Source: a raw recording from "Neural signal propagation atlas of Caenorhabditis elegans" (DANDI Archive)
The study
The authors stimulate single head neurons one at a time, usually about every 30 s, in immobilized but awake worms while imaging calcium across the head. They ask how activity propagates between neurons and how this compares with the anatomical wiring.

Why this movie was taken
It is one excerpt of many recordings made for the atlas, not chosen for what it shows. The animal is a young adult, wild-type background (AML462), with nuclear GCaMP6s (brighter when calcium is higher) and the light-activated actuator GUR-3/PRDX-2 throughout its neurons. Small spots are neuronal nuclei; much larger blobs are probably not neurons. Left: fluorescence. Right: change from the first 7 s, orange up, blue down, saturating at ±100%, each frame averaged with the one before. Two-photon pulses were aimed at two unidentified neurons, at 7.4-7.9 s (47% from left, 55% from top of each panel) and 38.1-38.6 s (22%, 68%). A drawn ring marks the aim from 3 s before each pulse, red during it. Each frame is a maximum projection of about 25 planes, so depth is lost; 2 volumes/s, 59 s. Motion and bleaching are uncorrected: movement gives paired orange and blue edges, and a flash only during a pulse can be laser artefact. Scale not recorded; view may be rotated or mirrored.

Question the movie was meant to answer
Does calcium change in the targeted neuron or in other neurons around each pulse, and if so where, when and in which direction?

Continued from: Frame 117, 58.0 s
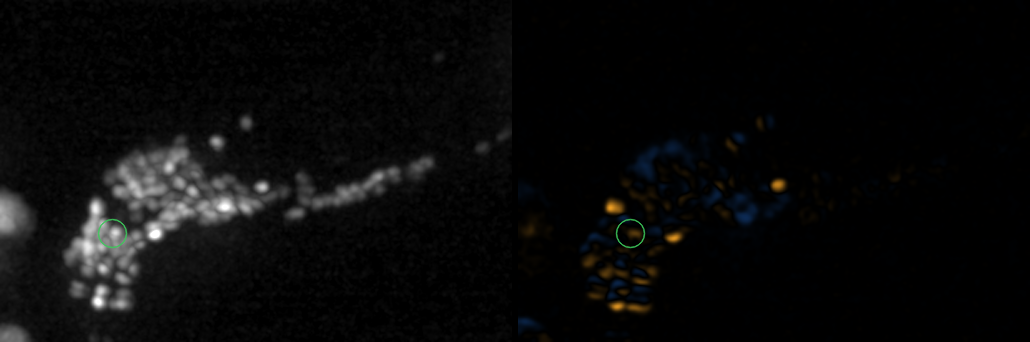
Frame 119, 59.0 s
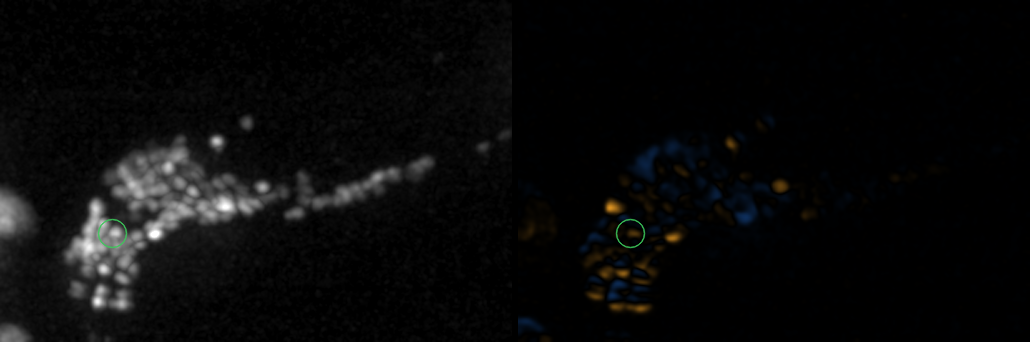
The long-active neuron on the ventral cord side of the first target remains above baseline at the end, though it has probably lost some calcium. Its GCaMP6s signal swings between about one and a half and two times its early level at 58.5 and 59.0 s, below the average of 53 to 55 s, so clearance may be starting to outpace entry.

Near the second target, the ringed neuron keeps a rise of about 40%, while the band neuron and the far-ganglion neuron facing the nearer ganglion stay strongly raised. Their persistence suggests continuing calcium entry, though slow sensor unbinding may help. The isolated neuron brightens in both of the last two volumes after sitting slightly below its early level, perhaps a new rise that the recording cuts off. The ventral cord neuron that was active earlier is back near its early level.

The movie ends with sustained activity in a few neurons and no prompt, strong response to either pulse. The delayed rises at both targets are plausible slow activation, because most targets in other recordings of this dataset behave that way, but repeated trials would be needed to separate them from spontaneous dynamics.

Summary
The worm's head neurons form ganglia around the nerve ring. Graded depolarization opens calcium channels, pumps and exchangers clear the calcium, and nuclear GCaMP6s reports the balance slowly. The first pulse (7.4-7.9 s) gave a flash and a small tail that faded by 9.5 s. From about 12.5-13.5 s the network changed together. Two neurons at the target site rose to about three times their early level, and far-ganglion neurons, a nearer-ganglion neuron and a ventral cord neuron rose too, while two nearer-ganglion neurons fell to half and a band neuron to 60%. This opposed state held until about 30 s. The nearer-ganglion neurons had recovered by about 36-38 s and most raised cells subsided by about 45 s, but the cell on the ventral cord side stayed raised. After the second pulse (38.1-38.6 s), a ringed cell stepped up at 45 s. The band neuron and a far-ganglion neuron climbed gradually from around 37-41 s and remained raised at 59.0 s.

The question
The movie answers this partly. Calcium rose in neurons at both target sites, but slowly: from about 5 s after the first pulse (outer and ringed cells, 12.5-13.5 s) and about 6 s after the second (45.0 s). In five other recordings of this dataset, seven of nine targets rose over several seconds, against usually 0-5% of other nuclei, so direct activation is plausible at both sites. The first ringed cell was not clearly first, however, because far-ganglion and nearer-ganglion cells changed within about a second of it. Other rises came in the far ganglion (19-20.5 s), nearer ganglion and ventral cord (20-30 s). The compact falls in the nearer ganglion (13-30 s) recovered, which movement or bleaching does not explain; they may be inhibition or lost excitation. A steady dimming near the brightest nuclei by the first target may be drift or bleaching. With one pulse per target, neither propagation nor its path is established.

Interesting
1. Groups of neurons rose and fell in opposition for about 20 s. AVA and RME neurons show such long, opposed states in other recordings (PMC13661047), so the pulse may have tipped a command-like state, or it may have been spontaneous. I am confident of the opposition, not of its cause or the cells. Identifying them and using sham pulses would test this.

2. Both sites became active about 5-6 s after their pulses, as most targets do in other recordings. GUR-3/PRDX-2 signalling may build slowly to a threshold; confidence is moderate. Repeated pulses at varied times and animals lacking the actuator would test this.

3. The first-site pair rose within about a second of each other, yet one stayed raised far longer. They may share input or gap junctions but differ in excitability or calcium clearance. I am confident of the different durations, not of coupling. Stimulating each repeatedly and removing their innexins would test this.

